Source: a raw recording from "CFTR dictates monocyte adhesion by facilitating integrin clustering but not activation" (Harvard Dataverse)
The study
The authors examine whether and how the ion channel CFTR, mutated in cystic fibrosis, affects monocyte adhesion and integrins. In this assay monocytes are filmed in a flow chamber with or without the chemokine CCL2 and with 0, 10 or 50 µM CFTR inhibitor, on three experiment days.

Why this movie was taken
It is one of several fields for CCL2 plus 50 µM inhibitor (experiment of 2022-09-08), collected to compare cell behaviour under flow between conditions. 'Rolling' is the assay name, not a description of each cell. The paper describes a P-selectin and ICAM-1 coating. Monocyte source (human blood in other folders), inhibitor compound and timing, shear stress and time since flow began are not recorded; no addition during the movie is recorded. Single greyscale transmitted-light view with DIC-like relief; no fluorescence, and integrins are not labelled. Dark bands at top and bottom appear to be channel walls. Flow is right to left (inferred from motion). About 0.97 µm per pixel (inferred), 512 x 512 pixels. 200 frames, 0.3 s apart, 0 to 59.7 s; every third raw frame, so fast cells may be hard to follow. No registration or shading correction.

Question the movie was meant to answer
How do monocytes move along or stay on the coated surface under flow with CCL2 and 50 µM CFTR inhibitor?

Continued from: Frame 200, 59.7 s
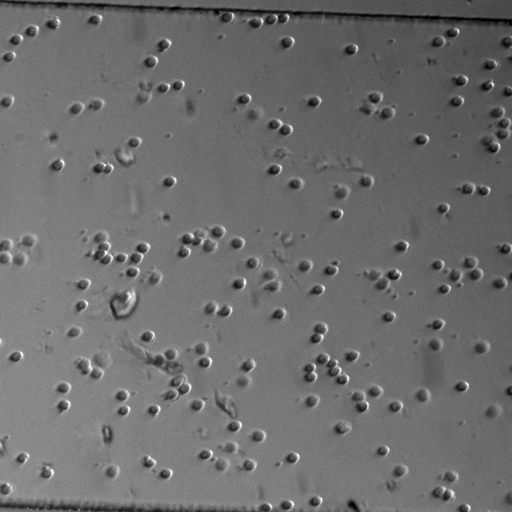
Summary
Monocytes on this coated floor form two coexisting populations. Rollers creep downstream with flow, mostly at about 2–6 µm/s with a median of 3–4, and their hops and stops fit P-selectin–PSGL-1 bonds breaking and re-forming. One outlier rolls at about 15 µm/s from the upstream part of the field to its downstream edge over 28 s without arresting. Holders keep their places, as expected if CCL2-activated integrins bound ICAM-1, although neither molecule is visible here. Both groups are present from 0 s. Rollers hop and are caught again (3.3–3.6 s, 26.1–27.0 s), and some vanish after slow rolling (7.8–8.1 s) or after long holds against debris (9.6–10.2 s, 30–31 s). They bunch behind slower or held cells and then disperse (15.9–18.9 s, 20.4–22.2 s). A clump of at least six cells arrives intact, piles onto a holder and breaks up (47.1–51.3 s) while the holder stays. About 100 sites hold still over any 6 s, a count that barely changes, while rollers fall from roughly 75 to 50. Some 80 sites, including a few debris pieces, stay occupied without a break from 0 to 59.7 s, and their cells stay round.

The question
With CCL2 and 50 µM inhibitor, monocytes both roll reversibly and hold for at least a minute. The movie answers this descriptive question well, but not why cells hold: debris, neighbours or poor cell condition could also keep them in place, and I saw no clear spreading or crawling. In other work, CFTR-deficient monocytes activate integrins normally but cluster them poorly, which weakens adhesion (PMC13685610); neither step is visible here. Whether the inhibitor changes arrest is not settled by a few same-day fields. The fraction of cells staying put over 6 s is 56–63% here, but about 28% and 79% in two other fields of this condition, about 49% and 81% in two CCL2-only fields, and 19–24% in one field without either. The inhibitor and CCL2-only fields overlap, so all fields and experiment days are needed, with matched cell density and time since flow began.

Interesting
First, the lasting holders at 59.7 s were already in place at 0 s, and I could confirm no roller becoming one: apparent stops were rollers slipping past a holder that stayed. Rollers thin out without adding to the holders. Arrest may happen early, or conversion may be slow or impaired. Confidence is moderate, because overlapping cells can confuse identities. Tracking every cell from flow onset in all conditions, with LFA-1 or Mac-1 blockade, would test this.

Second, held cells repeatedly delay rollers, creating clusters that later disperse, and at least one cluster came in already formed. Contact, altered local flow or weak cell–cell bonds could do this, which would make arrest counts depend on crowding. I am confident of the delays, less so of the cause. Lower cell density, bead obstacles or PSGL-1 blockade on attached cells would help separate them.

Third, most pale, soft-edged cells stay fixed throughout, though a few roll. Faint discs also occur, one fixed by the lower-left debris from the start and one drifting in from upstream near 18 s, so some may be dead cells or remnants. They could inflate adhesion counts, since roughly a quarter of the lasting held sites look pale. Confidence in their identity is low. A viability dye, annexin V and CD14 staining would test it.

